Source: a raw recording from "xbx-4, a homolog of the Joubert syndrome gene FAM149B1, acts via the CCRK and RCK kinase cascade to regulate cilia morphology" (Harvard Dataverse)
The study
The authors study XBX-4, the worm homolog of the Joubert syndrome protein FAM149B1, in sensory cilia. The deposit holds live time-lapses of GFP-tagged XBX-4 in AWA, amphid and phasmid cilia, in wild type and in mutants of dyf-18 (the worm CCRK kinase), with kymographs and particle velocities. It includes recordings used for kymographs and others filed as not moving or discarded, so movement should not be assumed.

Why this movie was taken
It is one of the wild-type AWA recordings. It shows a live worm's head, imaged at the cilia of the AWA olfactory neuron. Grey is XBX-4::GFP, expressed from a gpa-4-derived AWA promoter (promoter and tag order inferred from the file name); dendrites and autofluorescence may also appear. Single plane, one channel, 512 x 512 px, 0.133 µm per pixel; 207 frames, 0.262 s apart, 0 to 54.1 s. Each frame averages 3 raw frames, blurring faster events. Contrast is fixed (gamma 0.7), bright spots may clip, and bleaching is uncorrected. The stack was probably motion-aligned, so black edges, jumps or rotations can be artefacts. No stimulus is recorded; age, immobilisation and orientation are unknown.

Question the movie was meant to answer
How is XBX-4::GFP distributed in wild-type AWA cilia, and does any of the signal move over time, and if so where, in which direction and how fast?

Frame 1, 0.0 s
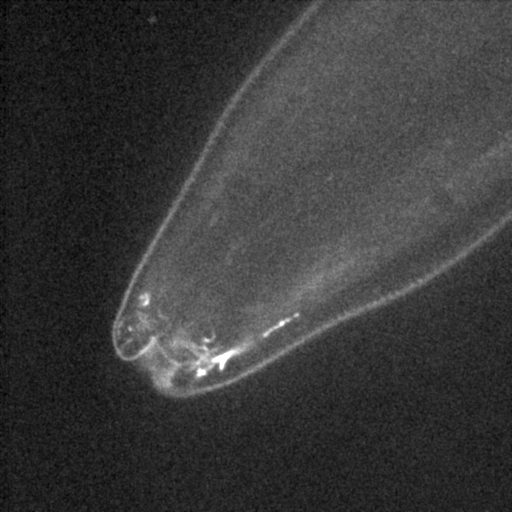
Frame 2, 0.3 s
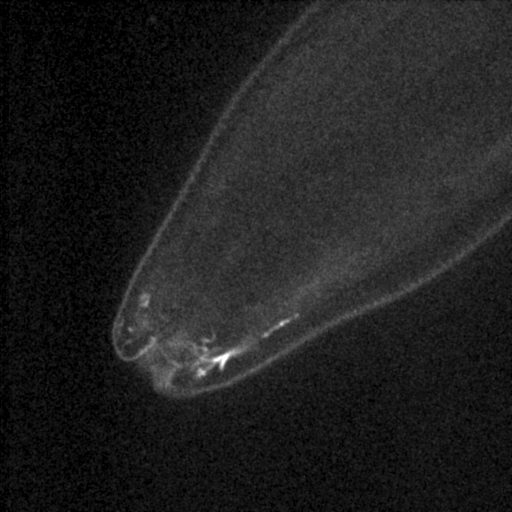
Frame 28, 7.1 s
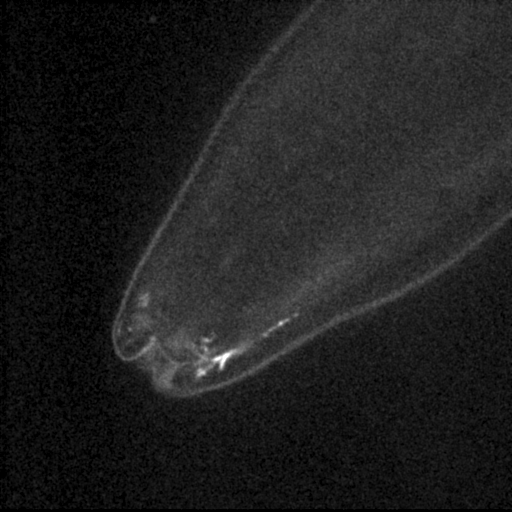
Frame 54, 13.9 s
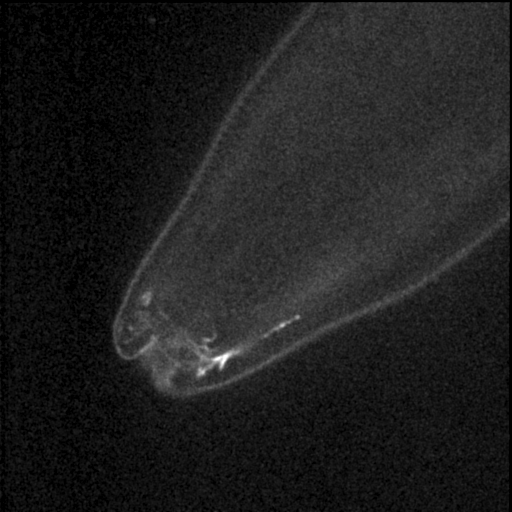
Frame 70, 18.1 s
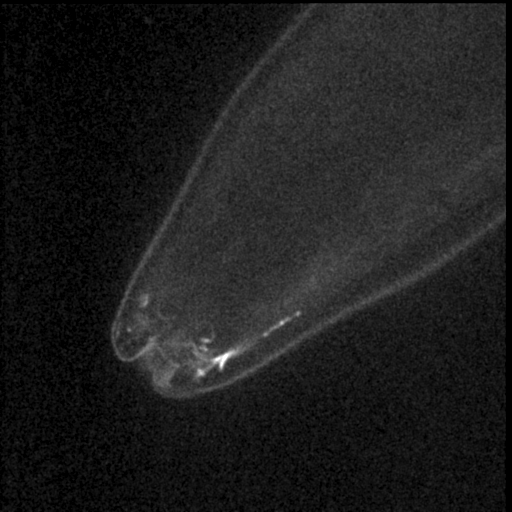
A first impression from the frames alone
One faint XBX-4::GFP pulse runs toward the cilium at about 2.2 µm/s past beads that stay still. Frames and earlier notes: between about 5.8 and 8.1 s a faint extra brightness advances roughly 5 µm forward along the line while the bright beads keep their places. Notes report that it stood out from frame-shuffled controls. The contact sheets alone do not resolve it. Established knowledge: typical IFT runs at about 0.5-1.5 µm/s inside cilia, and dendritic vesicles can move faster. Inference: if the line is dendrite, a small mobile XBX-4 fraction may travel toward the ciliary base on vesicles or with a fast motor, through a mostly immobile pool. If the line is a process running back from the ciliary base, the same direction would be a return toward the base. A focus sweep along a tilted line could mimic it, and this is a single track.

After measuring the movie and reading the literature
Possible single XBX-4 run near AWA cilium, unproven
In one worm a faint brightening runs once along a thin beaded neuronal process toward the cilium at roughly 1.8 µm/s; it may be moving protein, but it is a single event whose significance depends on how brightness changes are corrected.

First, what speaks against the claim: it is one event in one of six movies, and without correction for line-wide brightness changes it is not distinguishable from chance (p=0.93).

AWA olfactory neurons end in branched cilia. Here XBX-4::GFP fills a bright fork near the nose; behind it, after a blurred stretch, lies a sharp row of beads about 4.9 µm long. The first reader proposed a pulse along this row toward the cilium at 2.2 µm/s.

A faint brightening does advance at about frames 25-32, and not on parallel lines. After subtracting each frame's line median it is the strongest track in the movie (z 5.7 against 4.3), p=0.033 against block shuffles. Its speed is nearer 1.8 µm/s (1.45-2.1). Of seven corrections, five rank it first but only two reach p<0.05. Dropping frames 26 and 32 ends its lead.

The beads stay in place but change brightness: the rear brightens then dims while the front does the reverse. I tested whether such a seesaw, as from a slight tilt, suffices. Transplanted to 46 other times it never reached the observed score, and local widths changed little except at two beads. Seesaw plus noise therefore remains possible, not established.

Processing matters. Averaging three raw frames smears a run over about half a micrometre per frame but should not create an ordered advance; a single plane can turn tilt into apparent movement; the authors' alignment was followed by my own registration, and the beads show only small residual motion. Raw frames could not be tested.

Other movies: 0 of 5 repeat it; three wild-type lines were sensitive enough, two lines were too faint. In dyf-18_018 trains run along two AWA processes, about 0.8 µm/s forward and 1.7 µm/s rearward, so XBX-4 does move in this dataset, as the deposit says, and 1.8 µm/s needs no unusual motor.

If the row is dendrite, the run resembles OCR-2 delivery in other sensory neurons (PMC9300729); if it is a backward branch it is retrograde. Motor, carrier and compartment are untested. The source paper could not be read.

Judgement: transport about 50%, seesaw plus noise 35%, chance 15%; dendritic delivery of XBX-4 about 15%. What is left as new is a single candidate, ordinary in kind. Raw frames and two-plane recording would decide.

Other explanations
1. Brightness seesaw from slight tilt, plus noise, about 35%. FOR: rear bright/front dark reverses by frames 31-32; the largest front-to-rear swings of the movie start at 24-25; subtracting the seesaw only in frames 21-37 lowers the event to 2.7-2.9, though subtraction also removes part of any real pulse; the rear bead is wider at 22-25 (1.72 px against 1.50) and the front bead at 26-29 (2.04 against 1.80). Transplants reach z 4.7 in 7-15%, and at 1.5 times size exceed 5.74 in 7-11%. AGAINST: 0 of 46 at measured size; motion <0.6 px and about 1° or less in frames 23-32; mean line width 1.60-1.69 px and the fork stable; larger head movements give tracks of only about z 4.
2. Chance flicker alone, about 15%: block-shuffle p=0.016-0.066 after median, mean or gain removal, but 0.15-0.93 under the other four corrections, in an event picked from the same movie.
3. If transport, line is dendrite (delivery to the ciliary base) or a backward-pointing branch (retrograde). wt_047 and wt_053 contain rearward processes; a blurred gap separates our line from the fork. Not decidable in one plane.
4. Wall or global light change: disfavoured, parallel lines flat. Repeated frames: none.

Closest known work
PMC9300729 (opened, passages read), nearest: OCR-2 molecules run directionally in the dendrite toward the periciliary compartment; its simulation uses 1.5 µm/s. Same: fast run toward a ciliary base. Differs: membrane channel, other chemosensory neurons, single-molecule imaging.
PMC11593760 (opened, passages read): ODR-10 puncta move in AWA dendrites, retrograde from cilium to soma on odour; IFT in AWA measured in the stalk. Same neuron; different protein and direction.
Record of PMC8692433 (opened; paper not available): same protein, neuron and movies; movement in cilia quantified.
PMC9391949 (opened, passages read): AWA cilium and dendritic-branch shapes with the same promoter type; no transport in the passages read.
PMC13126320 (opened, passages read): xbx-4 behaviour; no XBX-4 transport in the passages read.
Left as new, if real: XBX-4 rather than a receptor or channel on this process, one event.

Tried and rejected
My first conclusion, that tilt was the leading cause, was weakened by the transplant and local-width tests. Track widths 1-3 px and detrending over 21-81 frames keep the event on top; omitting common-mode removal does not. Extending the trace past either bead lowers it to 3.7-4.2, below another track in each case. wt_053 tracks at about frames 110-170 are slow bead drift. The very high dyf-18_018 scores in a check came from normalising across a blackout and fell below the null on frames 3-165; traffic there is shown by eye and by cross-correlation (0.45 in each process). The scan therefore tests for rare bright runs, not frequent traffic. wt_047 back branch (4.8-4.9) and dyf-18_014 (5.63 at 0.6 µm/s, reverse) gave scores in lines where injected pulses were not recovered, and are not counted.

